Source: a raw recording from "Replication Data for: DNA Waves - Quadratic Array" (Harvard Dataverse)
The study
The authors push solutions of purified, fluorescently stained DNA by pressure through a microfluidic channel holding a square array of fixed micropillars, and film the fluorescence. DNA length, concentration, buffer and pressure vary between recordings. It is cell-free: no cells or enzymes, and single molecules are not resolved.

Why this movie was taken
It is one of many recordings across conditions, not chosen for what it shows, and may be uneventful. Here: phage lambda DNA (48.5 kbp), 50 ng/uL in 0.13x TE, nominal 2000 mbar; when pressure was switched on or off is unknown. Single panel, widefield, 10x, mid-array (inferred from file name). Grey is DNA-bound dye (YOYO-1 per the paper); brightness roughly follows local DNA amount and illumination. Pillars (pitch about 18 um) and walls are dark. About 1.60 um/pixel (inferred). 225 consecutive raw frames, 21.0 ms apart, exposure 19 ms, 27.62 to 32.33 s of a 60 s recording. Contrast is fixed within this movie (gamma 0.8) and not comparable with others. Flow direction is not recorded, and fluid can pass several pillars between frames, so apparent motion may mislead.

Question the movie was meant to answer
How is DNA fluorescence distributed among the pillars at this pressure, and does the distribution change over time, and if so how?

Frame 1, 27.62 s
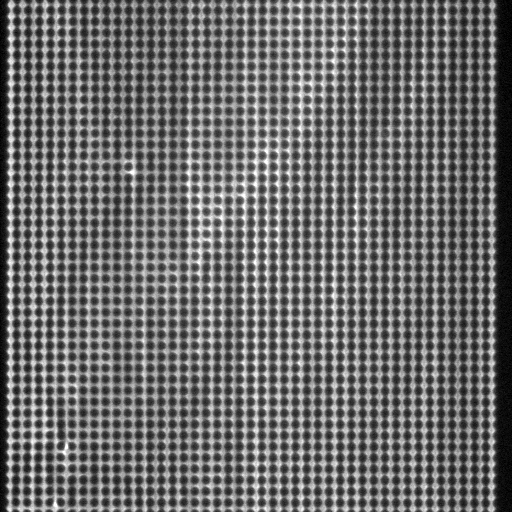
The system is a solution of lambda DNA, long flexible molecules that coil at rest and stretch when flow pulls on them. At 50 ng/uL the coils probably touch or overlap, and in this dilute buffer weak charge screening should swell and stiffen them, so the fluid can be viscoelastic. Pressure drives it between fixed pillars, where each gap shears and extends molecules that recoil if given time. In other polymer solutions, stored elastic stress can destabilise such flow even without inertia. The recording asks whether DNA stays evenly spread or gathers into patterns, and whether they move.

Here the DNA already fills the array but unevenly. An oblique, irregular band of brighter fluorescence crosses many pillar rows, beside a dimmer region. Toward the side walls and through much of the array, DNA forms continuous lanes parallel to the walls, with weaker signal in the gaps between successive pillars in a column. Along the band and on its dimmer side, those cross-gaps are filled more strongly, suggesting locally altered flow or DNA conformation. A few intense spots beside pillars may be trapped DNA or aggregates. The band could be an elastic flow structure, but one frame cannot show whether it travels or persists, nor establish flow speed or direction.

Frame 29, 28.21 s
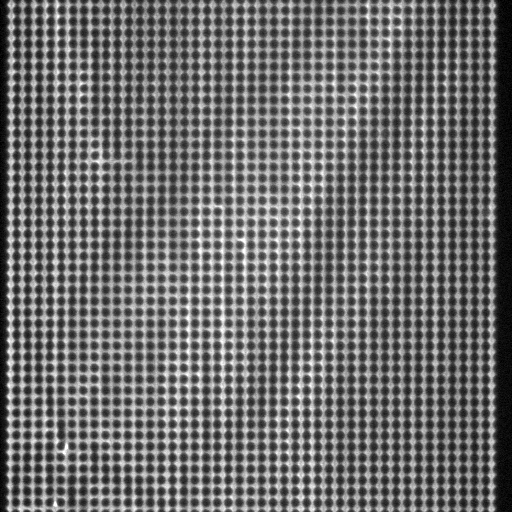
The DNA pattern is dynamic: oblique bands of enriched DNA travel through the array, leftward across the lanes, which is equivalent to moving up along them. Followed from frame to frame, a band climbs the lanes at roughly 2 mm/s while its tilt is largely conserved. Within about 0.1 s the initial band gave way to two roughly parallel bands with a depleted strip between them. One broad, bright band then dominated around 27.9 to 28.0 s, two returned by 28.1 s, and now the main band's right edge lies nearer the right wall than at the start. Free lambda DNA diffuses less than a micrometre in 0.1 s, so the moving solution must reorganise it. Faster bands could not imitate this travel, because each 19 ms exposure would largely blur them away. This is pattern speed, and need not equal fluid speed. The train is probably elastic waves in which stretched DNA diverts the flow and gathers more DNA; pressure-driven lambda DNA forms such travelling concentration waves in other square pillar arrays (PMC10893274).

Lanes near the right wall stay comparatively regular. The lower-left spots stay put, supporting DNA caught on pillars, whereas the upper-left spot faded and a thin cross-gap strand now lies nearby, suggesting weaker or rearranging attachment.

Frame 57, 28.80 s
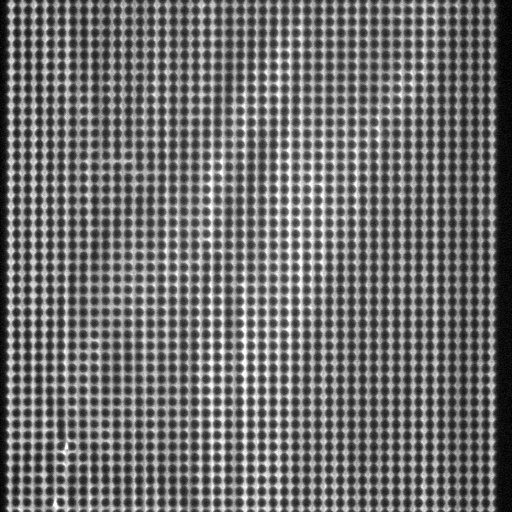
The solution keeps sending oblique DNA-rich bands leftward and up the lanes, with no sign of settling. Two bands at 28.3 s gave way to a single dominant band by 28.5 s, with several bands again from 28.6 s. By 28.8 s the brightest DNA lies in steeper streaks, partly drawn out along lanes parallel to the walls.

The right edge of the 28.5 s band is informative, and because bands move left it is the rear edge. Within the band, DNA fills the lanes and cross-gaps; just to the right, where the band has passed, DNA lies mostly in lanes, with weak signal between successive pillars in a column. The edge therefore separates two local arrangements as well as marking enrichment. In other square arrays, the gaps between pillars along the flow become DNA-poor stagnant zones, and vortices there collect and shed DNA (PMC10893274). Probably the gaps here fill as a band arrives and empty behind it, with elastic stress from stretched molecules driving the exchange. Irregular recurrence fits elastic waves or fluctuations.

The lower-left spots persist, and the upper-left cross-gap strand reappears in the same row, so it is probably pillar-anchored DNA that flow repeatedly reshapes.

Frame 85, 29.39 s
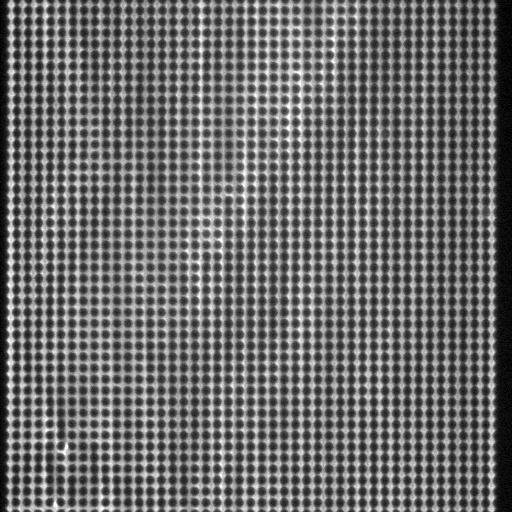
The DNA solution keeps renewing its oblique bands, and each can be followed leftward before another takes its place. From 28.8 to 29.0 s the right-hand, rear edge of the enriched DNA moved leftward as the band narrowed. Three bands occupied the array at 29.1 s, then a sharp rear edge stood well to the right at 29.2 s and travelled progressively farther left by 29.4 s, crossing nearly one pillar column every 21 ms. This is equivalent to the tilted band moving up along the lanes at close to 2 mm/s. Bands therefore replace one another by travelling through.

Across the current edge, DNA fills cross-gaps on the left but sits mainly in lanes on the right, where the band has already passed. That repeats the 28.5 s contrast, supporting a recurring switch in local flow or DNA conformation, probably driven by elastic stress.

The upper of the two lower-left deposits has become hook-shaped beside its pillar, fitting anchored DNA that flow deforms without dislodging; the upper-left strand also varies in brightness.

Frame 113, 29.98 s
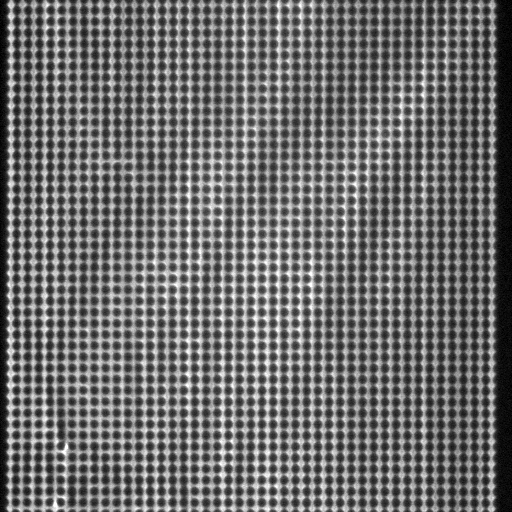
The DNA solution repeats its replacement cycle, as successive bands pass through leftward and up the lanes. A broad, intense band dominated by 29.7 s, after two bands at 29.6 s, and its sharp right edge then moved left by about one pillar column every 21 ms to 29.9 s. By 29.98 s a new band stands well to the right, while DNA-rich remnants persist toward the centre and left. New bands have entered from the right at irregular intervals, more like fluctuating elastic waves than a strictly periodic train.

Cross-gap filling again ends near the band's right edge, with lane-dominated DNA behind it, so local conformation or flow probably switches as each band passes.

The lower-left deposit stays anchored. The gaps between successive pillars just above it hold unusually little DNA, while the gaps below it are filled. The deposit probably obstructs or diverts local flow, but whether the depleted gaps are its wake is unclear.

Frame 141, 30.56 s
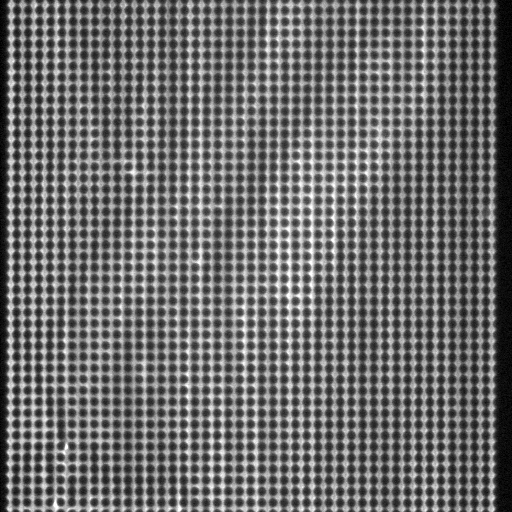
The DNA solution keeps renewing its bands, and this interval shows the same pillars switching between two local arrangements as a band travels over them. After paired bands at 30.16 s, one broad band fills much of the array by 30.27 s, and its right edge has moved farther left at 30.37 s. The pillars left behind then hold DNA mainly in lanes, with weak cross-gaps. A new band arrives there by 30.46 s, and at 30.56 s it is broader and farther left, with cross-gaps filled around many of those pillars. In this region the signal rises by roughly 70% in the cross-gaps and only about 25% in the lanes, so the gaps exchange DNA most strongly. Because the arrangement changes in place within about 0.2 s, fixed pillar defects cannot explain it. A passing elastic disturbance that fills the stagnant gaps probably does, though molecular conformation is not resolved.

The lower-left deposit stays put, and the DNA-poor gaps just above it persist while bands change, so they are tied to the deposit rather than to the bands. The upper-left strand is now brightest at one end, consistent with flow reshaping anchored DNA.

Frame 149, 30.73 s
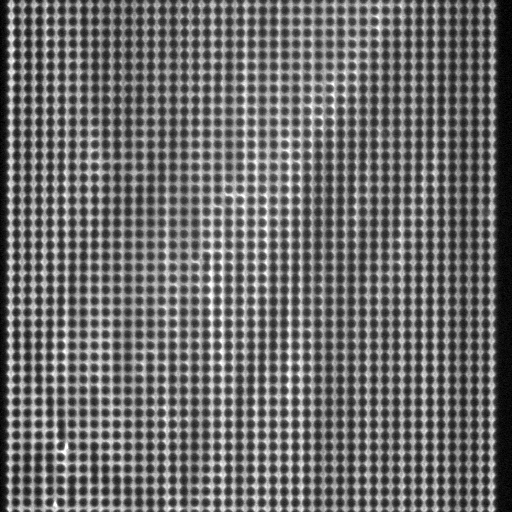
The DNA-rich band moves leftward as a coherent unit while keeping its tilt. Its right edge shifts nearly seven pillar columns in 0.17 s, in small, mostly steady steps even between frames 21 ms apart. The band really travels, at about 0.7 mm/s across the lanes, equivalent to moving up along them at roughly 1.4 mm/s, a little slower than earlier bands. This is pattern speed, not fluid speed.

As the edge passes, pillars that had filled cross-gaps revert to lane-dominated DNA, the reverse of the switch before 30.56 s. Filling and emptying each take about 0.2 s, so a pillar's gaps probably load DNA as a band arrives and shed it as the band leaves. Short, kinked cross-gap strands mark the band; they could be DNA carried sideways around pillars where elastic stress deflects flow, or strands caught on pillars. A weakly enriched lane segment to the right could be the next band starting.

The lower-left deposit flickers between star and hook shapes while anchored, with the DNA-poor gaps still above it. The upper-left spot faded by 30.65 s, leaving weaker signal farther left in the same row.

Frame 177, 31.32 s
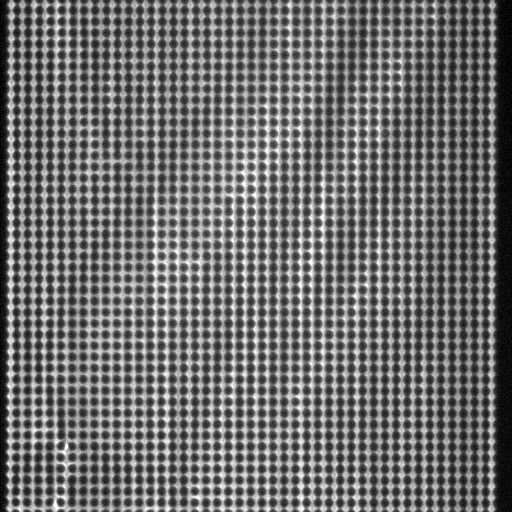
The DNA solution keeps sending tilted bands through the array, and each one is preceded and followed by depleted fluid. At 30.84 s a second band stands right of the first, across a dark wedge where cross-gaps are weak and even the lanes hold little DNA. By 30.92 s the right-hand band has moved left into part of that wedge. Paired bands return at 31.03 s, one broad band dominates at 31.13 s, it weakens by 31.22 s, and two bands with a depleted gap are back at 31.32 s. New right-hand bands thus recur irregularly, a few tenths of a second or less apart.

The depletion implies DNA is redistributed between bands, although stretching could also thin the signal; elastic stress probably drives both. At 31.03 s a band's lower left edge runs sharply along one DNA-poor lane, so lanes may locally limit sideways exchange.

The lower-left deposit stays anchored below its DNA-poor gaps, and by 31.32 s DNA brightens again around pillars beneath it, as it has done several times before, fitting anchored strands that flow repeatedly extends.

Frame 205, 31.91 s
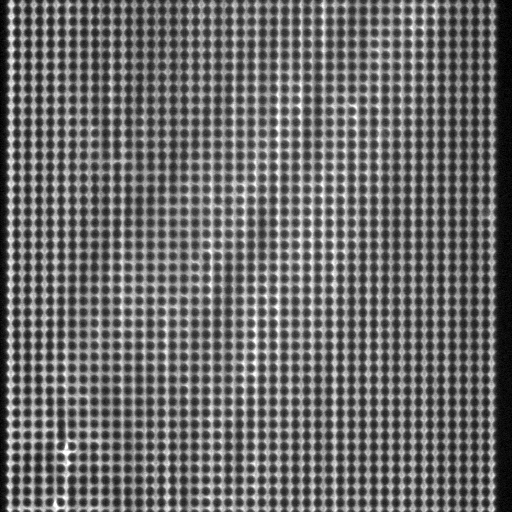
The DNA solution completes another replacement cycle, which can be followed as one band. By 31.43 s the right-hand band has broadened into the main band. At 31.51 s it dominates, with depleted fluid ahead of its upper left side, and its right edge then travels several pillar columns farther left by 31.62 s. To the right of that rear edge, DNA lies mainly in lanes with weak cross-gaps, so the earlier two-state contrast holds. A fresh right-hand band appears by 31.72 s, several narrow bands coexist at 31.80 s, and by 31.91 s they are weaker and broken into lane streaks and short kinked cross-gap strands. This fits an irregular train of elastic waves that split and overlap, with no sign of decay.

The lower-left deposit shrinks to a small spot at 31.51 s and regrows into a cross by 31.91 s. DNA on the pillars beneath also fades and returns, so flow-driven recoil and extension of anchored DNA is likely. The upper-left spot brightens briefly at 31.62 s.

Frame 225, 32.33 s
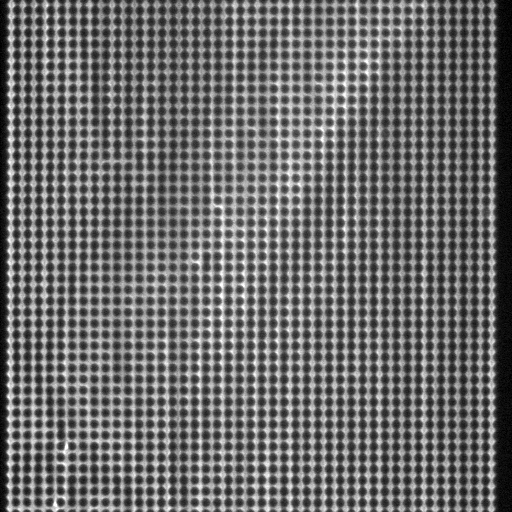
The DNA solution ends the recording still producing travelling bands. The broken bands of 31.91 s gather into one oblique band by 31.97 s, which intensifies and moves leftward to 32.06 s. A second band appears to its right at 32.12 s and strengthens as the first fades. By 32.33 s the second band has moved left to become the main one, its right edge shifting more than six pillar columns in about 0.13 s, or 0.9 mm/s across the lanes, somewhat faster than at 30.73 s. Behind it, to the right, DNA again lies in lanes with weak cross-gaps.

Stretched DNA probably keeps storing and releasing elastic stress around the pillars, renewing irregular waves with no net decay over 4.7 s. Flow direction and molecular conformation remain unseen; the waves move up the lanes, but elastic waves need not travel with the fluid.

The lower-left deposit shrinks from a cross to a small spot, fitting anchored DNA recoiling or shedding material. One kinked strand recurs at the same pillar on the band's left flank, so it is probably caught DNA rather than DNA being swept sideways.

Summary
Lambda DNA coils in this dilute buffer probably approach or exceed overlap, so pressure-driven flow between the pillars stretches them and stores elastic stress. That stress probably deflects the flow and gathers DNA into bands; lambda DNA forms similar travelling concentration waves in other square pillar arrays (PMC10893274). Here DNA was already uneven at 27.62 s, with an enriched oblique band crossing many pillar rows. Throughout the recording, bands travelled leftward, equivalent to moving up the lanes at about 1.8 mm/s, while keeping nearly the same tilt. They split, merged and were replaced at irregular intervals averaging about 0.3 s. As bands passed, the same pillars switched between filled cross-gaps and DNA mainly in lanes, within about 0.2 s each way. Depleted fluid separated bands, clearly at 30.84 and 31.32 s. Some deposits stayed anchored throughout. Activity neither settled nor decayed over 4.7 s. Flow direction, molecular stretching and stress were not measured.

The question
DNA is unevenly distributed: bright oblique bands alternate with depleted regions, superimposed on lanes parallel to the walls. The change is strongest in an oblique zone from the upper right through the centre, and weak beside the right wall. The distribution changes continuously, as bands travel, split and renew irregularly. The movie answers this clearly: smooth 21 ms steps recur throughout, and a train fast enough to alias would be largely blurred away by the 19 ms exposure. Recordings of the same field at 1500 and 3000 mbar agree, with the same tilt and direction and speeds of about 1.4 and 2.7 mm/s, so band speed rises nearly in proportion to pressure. The movie answers only partly how much DNA is redistributed, because brightness also reflects possible conformation changes. It cannot establish the cause, or when the pattern began.

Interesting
1. Pillars alternate between cross-gap-filled and lane-dominated DNA as bands pass (30.37 to 30.77 s), and the gap signal changes more than the lane signal. In other square arrays, vortices in these gaps collect and shed DNA (PMC10893274), and in arrays of triangular pillars waves can bring abrupt accumulation in such vortices (PMC10603618). The bands here could be waves of gap loading and shedding. The switch is fairly certain; its cause is a guess. Tracer beads with faster imaging at higher magnification, plus sparse labelled DNA, would separate flow from stretching.

2. Bands keep one tilt in this field, at all three pressures, although circular pillars are reported to give two mirror-image wave types with equal probability (PMC10603618). A slight misalignment, an upstream disturbance or cooperative selection by neighbouring bands could choose it. The tilt is clear; its origin is unknown. Whole-array imaging, repeated starts, reversed flow and rotated pillars would test this.

3. The lower-left deposit changes shape while anchored. The gaps just above it are DNA-poor and those below it are filled. In the 1500 mbar recording the deposit is missing and the gap just above its site is not depleted; at 3000 mbar both are present, so the deposit probably causes the depletion. The depleted gaps could be a wake, implying upward flow, or the filled gaps could hold trailing strands, implying the opposite. I am confident of the anchoring but not of the direction. Reversing flow should move the depletion, and DNase should remove the deposit if DNA holds it together.

